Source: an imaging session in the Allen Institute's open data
# Deep visual cortex in a mouse that brakes before it answers

This mouse was scored as noticing about half of the picture changes it was shown. Its legs tell a different story. It ran for most of the hour, licked almost only when it had stopped, and braked after nine changes in ten, against about four in ten comparable repeats. Most of its "misses" were answers that came a fraction of a second late.

That habit splits the trials three ways: answered in time, answered late, and passed at a run. The excitatory cells recorded deep in its primary visual cortex reported the new picture about equally well in all three cases. They differed afterwards. While the mouse stood at the spout, their visual responses fell by up to about half, and they recovered almost as soon as it moved off. In this patch of cortex, the response to a change says little about what the mouse will do, while what the mouse does strongly shapes the next response.

## The circuit and the experiment

Primary visual cortex (V1) receives the retinal image by way of the thalamus. Each of its excitatory cells responds to particular patterns in a small part of the visual field, its receptive field. The 190 cells studied here lay 375 micrometres below the surface, at about the transition from layer 4, the main target of the thalamus, to layer 5, which sends output to other cortical areas and to subcortical centres. Depth alone cannot assign them to either layer.

The cells, in a five-month-old female, made the calcium indicator GCaMP6f and were imaged 31 times a second. Responses are given as a percentage rise in fluorescence, an indirect measure of firing. The glow of the surrounding mesh of axons and dendrites, the neuropil, has been subtracted and serves as a separate measure of pooled local activity.

The head-fixed mouse stood on a running disc while a natural photograph flashed for 0.25 s every 0.75 s. After an unpredictable number of repeats, another of eight photographs took its place. A lick within 0.75 s earned water, and an early lick postponed the change. A few flashes were omitted. The pictures, called A to H here, were fairly new: the mouse had trained on another set and had met these in only two earlier sessions. Five minutes of grey screen came before and after the task, and ten showings of a 30-second film ended the session.

## Most misses were late answers

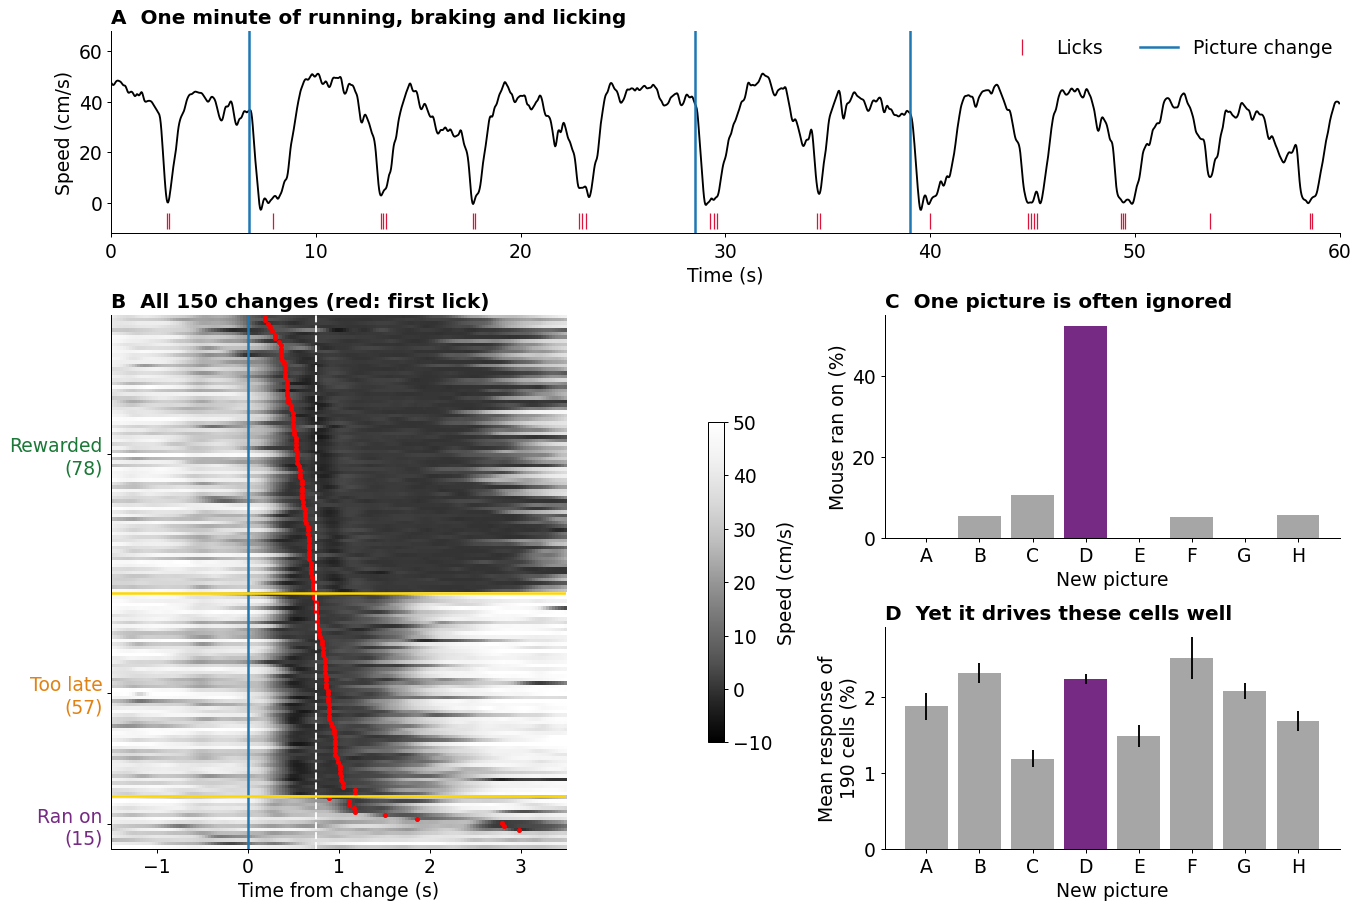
The mouse ran at a median of 33 cm/s and interrupted itself about every 4.7 s to stop and try the spout. It earned water on 78 of 150 changes (52%). It also licked on 7 of 22 sham changes (32%), so by the usual score it was a poor performer.

Yet after 135 of the 150 changes (90%) it slowed below 10 cm/s before the deadline, which is the dashed line in the figure. After repeated pictures, at moments matched for speed, deceleration and time since the last lick, it did so only 38% of the time. The extra braking began about 0.2 s after the new picture appeared. In 57 of the 72 official misses the mouse came to a halt and then licked too late, at a median of 0.88 s and always by 1.2 s. Only 15 times did it run on, and in five of those it licked soon after the next flash.

Speed helped decide the score, because a fast mouse needs longer to stop. From the slowest third of approaches to the fastest, rewards fell from 70% to 36%, while braking fell only from 92% to 84%. But most of the lost time came after braking. On late trials the mouse had slowed by a median of 0.35 s, hardly later than the 0.29 s of rewarded trials, and then waited 0.57 s before licking. The wait was 0.25 s on rewarded trials and only 0.12 s at its unprompted stops. One guess is that a change briefly freezes the animal, another that so abrupt a halt leaves it off balance.

A halt with a late lick followed only 2% of the matched repeats, so these misses are good evidence of detection. Some rewards, by contrast, came from stops the mouse would have made anyway. Hits and misses in this animal therefore do not divide seen changes from unseen ones.

## Each picture has its own small group of cells

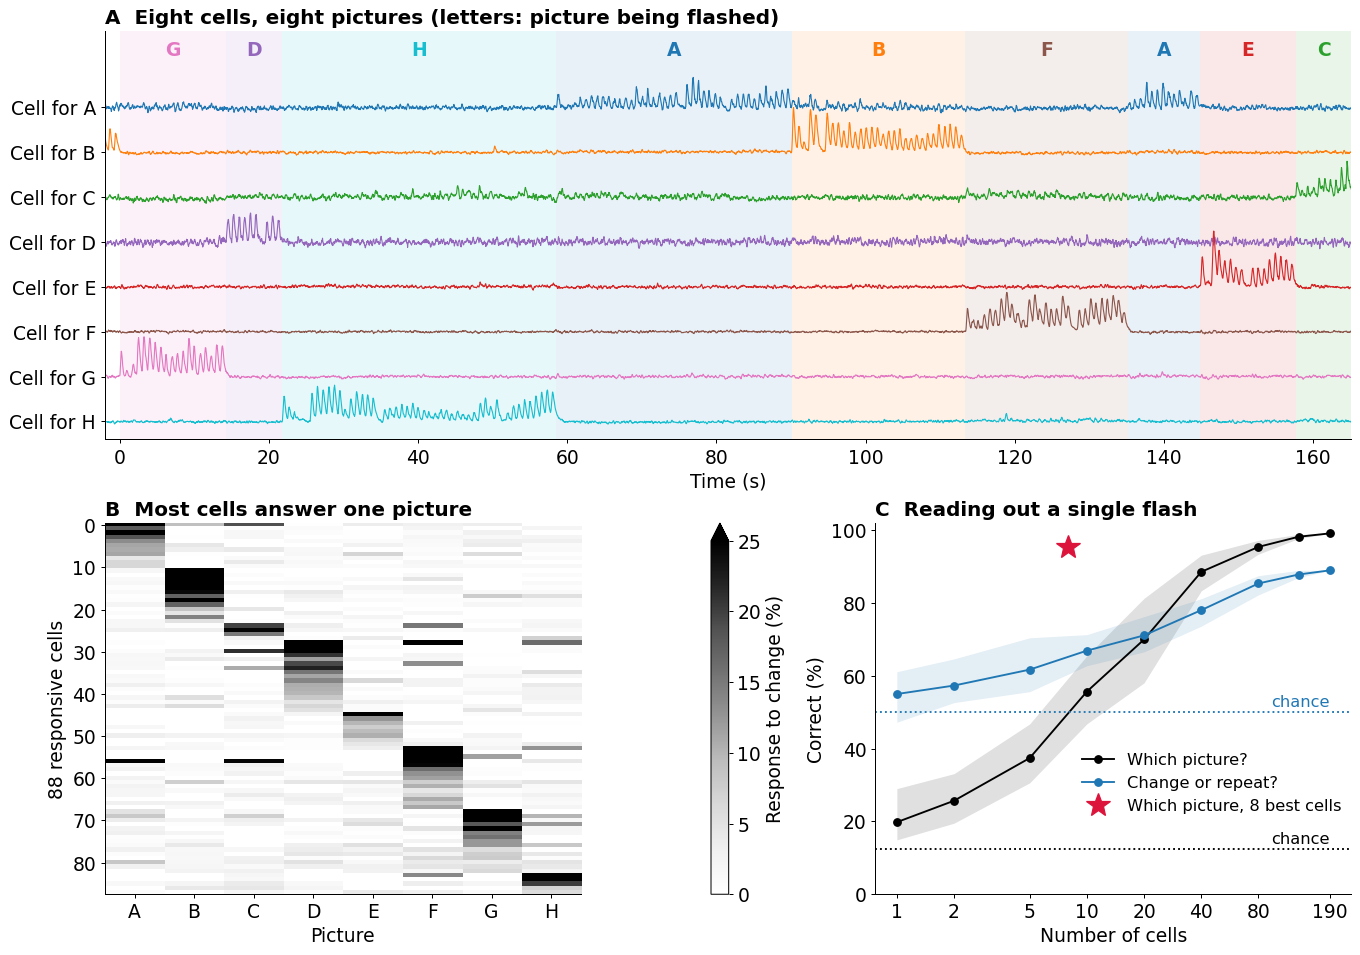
Of the 190 cells, 88 (46%) responded reliably to at least one picture with a rise of 5% or more, and 69 of these responded to just one. Each picture recruited 7 to 21 cells. The best of them pulsed flash after flash for as long as their picture was showing and lay almost flat through the other seven. Cells that shared a picture were no closer together than other responsive cells.

A simple linear readout of the whole population named the picture on 99% of flashes it had not been trained on, where chance is 12.5%. Ten randomly chosen cells gave 56%, twenty gave 70% and forty gave 89%. Eight well-chosen cells, one per picture, gave 95%. Random samples need to be large mainly because they must happen to include a cell for every picture.

The code was also fast. Fluorescence began rising within 0.1 s, and activity between 0.10 and 0.16 s identified the new picture on all 150 changes, just ahead of the first sign of braking.

Such selectivity probably arises because a photograph seldom puts the right pattern in a given receptive field, and because the firing threshold hides weaker matches. The groups have soft edges: counting rises of 2% brings in 142 cells, only about half of which answer a single picture. The 102 cells without a clear response still identified the picture on 83% of flashes, but this may be leftover signal from their surroundings, since the neuropil around them did so on 97%.

## The cells report changes that the mouse ignores

The 61 cells that kept responding to repeats of their picture, called tuned cells below, gave the same response to a change whatever followed. Relative to the average for that picture, it was 1.00 on rewarded trials, 0.99 on late trials and 1.00 when the mouse ran on, with standard errors of 0.04 to 0.07. The population as a whole was, if anything, slightly more active on late trials than on rewarded ones. It identified the new picture on all 15 ignored changes. Nor did the tuned cells give unusually large responses before the mouse's unprompted stops.

The ignored changes were far from random. Ten of the 15 were changes to picture D. The mouse ran past 10 of 19 arrivals of D, against 5 of 131 arrivals of the other pictures, a concentration never reached in 100,000 shuffles. Even its nine stops for D were about as many as guessing would give. Yet D recruited 17 cells, the second largest group, and the mean population response was 2.4% when the mouse ran past D and 2.1% when it stopped. Picture C drove these cells only about half as strongly and stopped the mouse 17 times in 19. The failure was also one-way: the mouse braked for 18 of 19 changes away from D.

Asymmetries between pictures are known in this task, and a model with depressing synapses partly reproduces them (Hu and colleagues, 2021, PLoS Computational Biology). Here the blind spot cannot be blamed on a weak response in the recorded patch. The decision may depend on another part of the visual field, or on later circuits that weight these cells unequally. Both are guesses, and 15 trials could hide a modest neural difference.

## Stopping to lick turns the visual response down

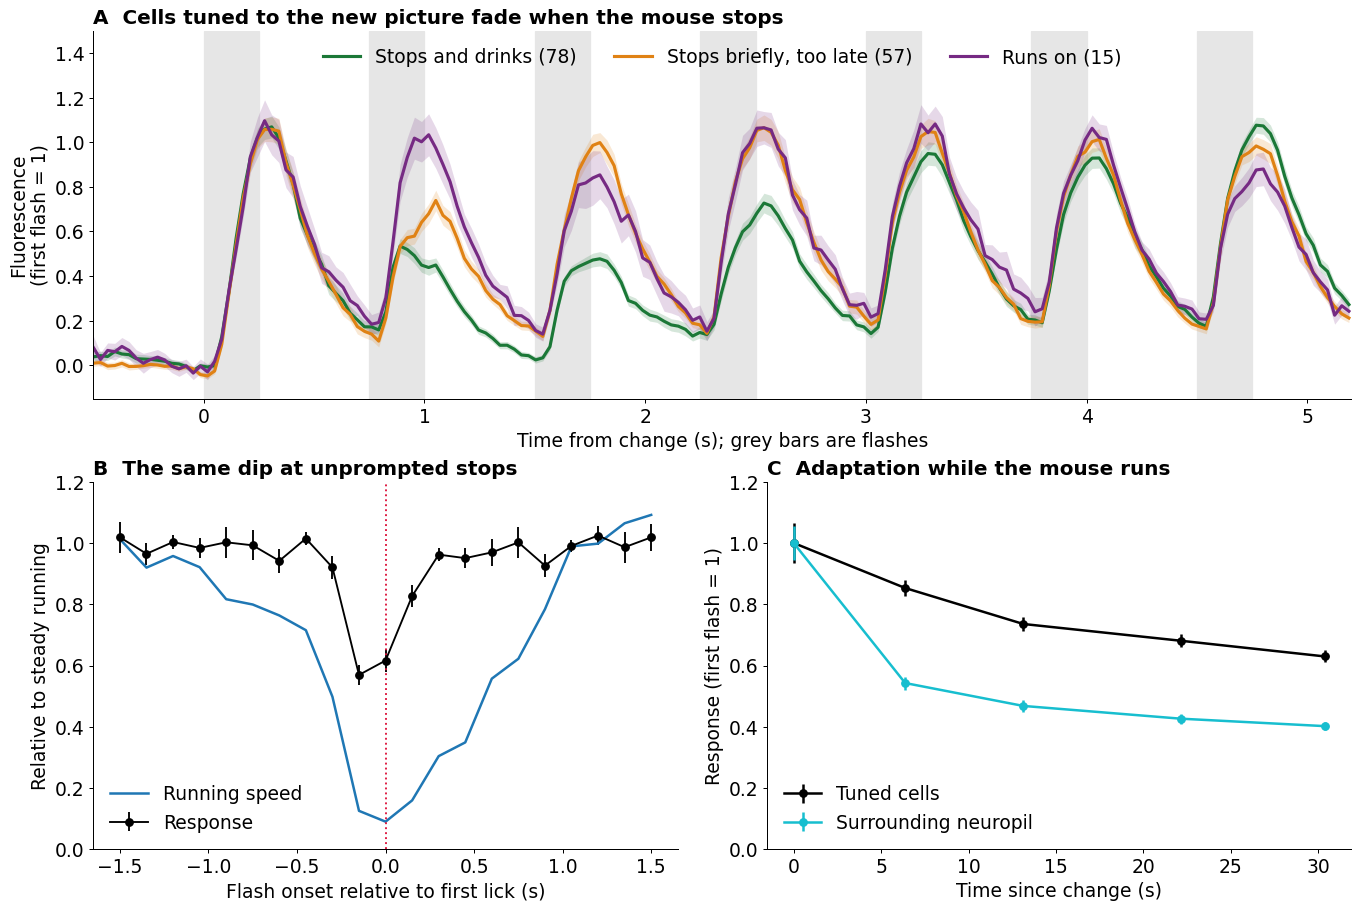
The three kinds of trial diverged on the second flash of the new picture. When the mouse had stopped and was drinking, the tuned cells gave 43% of their first response. When it had stopped for a late, unrewarded lick, they gave 64%. When it ran on, they gave 97%. By the third flash the late mouse was moving off and its cells were back at 90%, while those of the drinking mouse remained at 47%. By the fifth flash all three were near 90%.

Averaged over trials, this drop would pass for rapid adaptation to the new picture. But the pictures repeated in the same way on all three kinds of trial, and the drop followed the behaviour.

Unprompted stops, with no change and no water, confirm this. Most were brief, fell between flashes and cost the cells little. But the 106 flashes that began just before or at the first lick of such a stop evoked 57% of the running response (95% interval, 52 to 63%). The reduction appeared in 62 of the 71 pairings of a tuned cell with a picture it preferred. The population still named the picture on 93% of these flashes, so the message was weakened but remained legible.

The gain followed speed only near a standstill. Responses were 55% of their running size below 2 cm/s and 86% at 5 to 10 cm/s, but were the same at 25 and at 44 cm/s. Setting off was enough to restore them: flashes arriving 0.3 to 0.6 s after the first lick already evoked 96% of the full response, although the mouse was moving at only 12 cm/s. During two long halts with much licking, responses stayed low, at about 40%.

The brain shifts slightly when a mouse brakes, which could dim cells by moving them out of focus. That is unlikely to be the whole explanation. The resting brightness of the tuned cells changed by a median of less than half a percent. The tissue was also displaced more during late licks than during continued drinking, when suppression was deeper. Allowing for sideways tissue movement and eyelid opening did not shrink the drop at unprompted stops, though movement in depth was not measured directly.

Locomotion is known to raise visual responses in both V1 and the visual thalamus (Aydın and colleagues, 2018, Nature Communications). A brief withdrawal of that boost is one probable mechanism, and inhibition linked to licking is another. This mouse so rarely stopped without licking that the two cannot be separated.

## Adaptation is slower in the tuned cells than around them

Adaptation proper shows when only running flashes are compared. Across 30 long runs of a single picture, the tuned cells gave 85% of their first response after about 6 s and 63% after 30 s. They declined between those two times in 28 of the 30 runs. The neuropil fell much sooner, to 54% at 6 s, and reached 40% at 30 s. Even when the mouse ran on, the neuropil lost about a third of its response by the second flash.

Firing may fade faster than fluorescence suggests: firing events inferred from the calcium signal were down to 47% at 6 s in the tuned cells and 35% in the whole population. The tuned cells are also by definition the persistent ones. Among all 88 responsive cells, a repeat typically evoked 57% of the response to a change. Recovery seemed slow: a picture last seen within 30 s evoked 87% of its average change response, and one absent for over 200 s evoked 106%.

The circuit thus carries two messages, partly in the same cells. The pattern of activity says which picture is present, while its overall size says whether the picture is new. A change doubled the mean response of the cells and raised that of the neuropil 2.5-fold. Newness was harder to read from the cells than identity: twenty cells told a change from the preceding repeat 71% of the time and all 190 did so 89% of the time, against a chance level of 50%. With repeats that were also followed by braking, they managed 79%. Depression of recently used synapses could supply this memory, as Hu and colleagues proposed, though calcium signals cannot locate it.

A missing flash produced no comparable burst. Only five cells rose by more than 5% during the gap. None of the five was excited on average by repeated flashes, so release from suppression would explain them without any prediction signal. This fits a report from the upper layers that ramping between flashes is rare in excitatory cells, although with familiar pictures it is common in one class of inhibitory cell, the VIP cells (Garrett and colleagues, 2020, eLife). The mouse did not mistake gaps for changes either, braking on 27% of those tested against 45% of matched repeats.

## Small shifts of gaze help decide which cells vary together

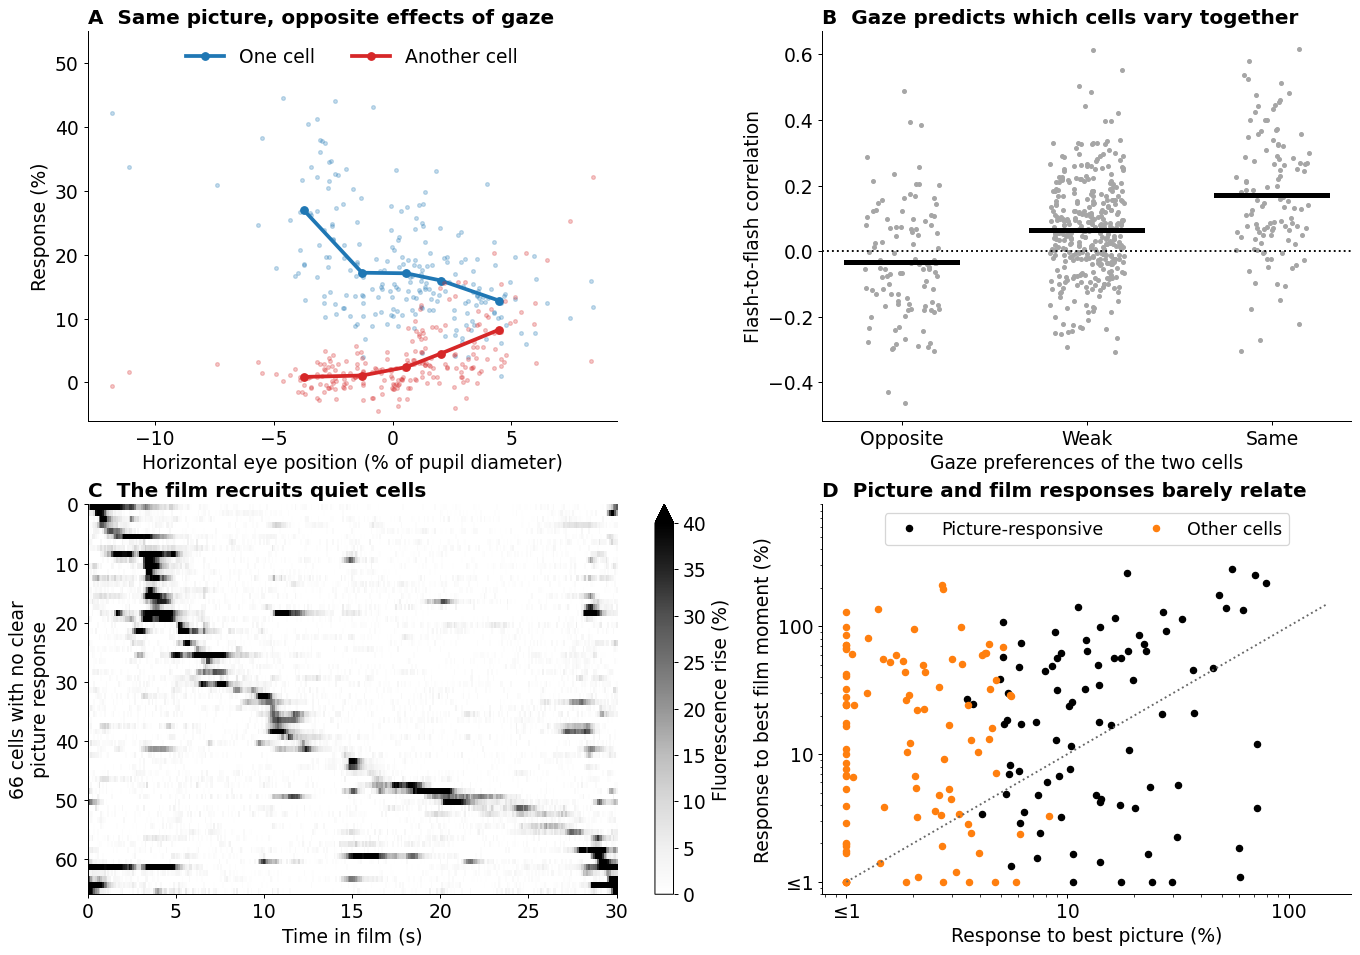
Even during steady running, a cell's response varied from flash to flash. Part of this apparent noise came from the eye, which could be tracked for 56% of the task. Horizontal eye position usually stayed within a range of about a tenth of the pupil's diameter, yet it clearly affected 26 of the 71 cell–picture pairings. Eighteen grew stronger as the eye moved one way and eight grew weaker. Across the same range of gaze, one cell's response halved while that of another, tuned to the same picture, rose from 1% to 8%. These preferences repeated in separate halves of the data (correlation 0.78).

Gaze accounted for 8% of the remaining response variance on average and 49% at most. Fluctuations in pupil size, the usual index of arousal, accounted for about 2%. The pupil widened by 11% over the hour, while responses held steady after the first ten minutes. A mouse that runs this much probably explores only a narrow range of arousal.

Cells tuned to the same picture fluctuated together weakly, with a mean correlation of 0.07, against 0.005 with cells tuned to other pictures. Gaze sorted these pairs. Those favouring the same eye position correlated at 0.17 on separate trials, and those favouring opposite positions at −0.04. Most likely each eye movement slides the photograph across the receptive fields, improving the match for some cells and spoiling it for others. Some apparent teams of cells are therefore partly made by the eye.

Removing the effect of gaze closed most of that gap but left the average correlation at 0.07, so something else is shared too. Common input could supply it, as could the known preference of similarly responding cells to connect (Ding and colleagues, 2025, Nature).

Ten cells also responded after rapid eye movements in one direction, beyond what the accompanying stops predicted, one of them with a rise of about 40%. That cell responded at least as strongly on the grey screen. V1 is known to receive a direction-specific signal about such movements from the pulvinar, a higher thalamic nucleus (Miura and Scanziani, 2022, Nature). With the screen lit, however, image motion on the retina could also explain these cells.

## A film wakes the cells that the task left quiet

On the grey screen the population was nearly silent, even though the mouse kept running. More than 60% of cells produced no large calcium transient in each grey period. The film, which earned no reward, reliably drove 128 cells (67%). It raised mean activity to about three times its level in the task, during which the screen was blank two-thirds of the time.

The film's cells included 66 of the 102 with no clear picture response. Each became active at its own moments in the film, and the sequence recurred on other showings (lower left of the figure above). Being a picture cell hardly changed the odds of being a film cell, 70% against 65%, and the strengths of the two responses barely correlated (0.14). Only 36 cells responded clearly to neither.

The typical cell's best film moment evoked an 18% rise, against 4.5% for its best picture. That advantage probably comes from variety, which gives each receptive field more chances of a match. Eight moments drawn at random from the film gave a best response of about 4% and drove 63 cells on average, no more than the photographs did.

The mouse ran slightly slower during the film, and activity in the last five minutes of the task was as low as its average, so neither running nor gradual drift readily explains the extra activity. Arousal might contribute, since the pupil could not be tracked reliably during the film. Still, much of the silence during the task seems to reflect how little of a cell's repertoire eight photographs can probe.

## What this session adds up to

In this one mouse, on one day, deep V1 held a fast and dependable description of the picture in a few cells at a time. Recent exposure wore that description down over seconds to tens of seconds, gaze shifted its weight among cells, and standing at the spout turned it down. Its strength at the moment of a change did not separate success from failure. Rewards were lost mostly in a pause between stopping and licking, and otherwise mostly on one picture that these cells represented well. No cells were manipulated, so whether the mouse relies on them remains untested.

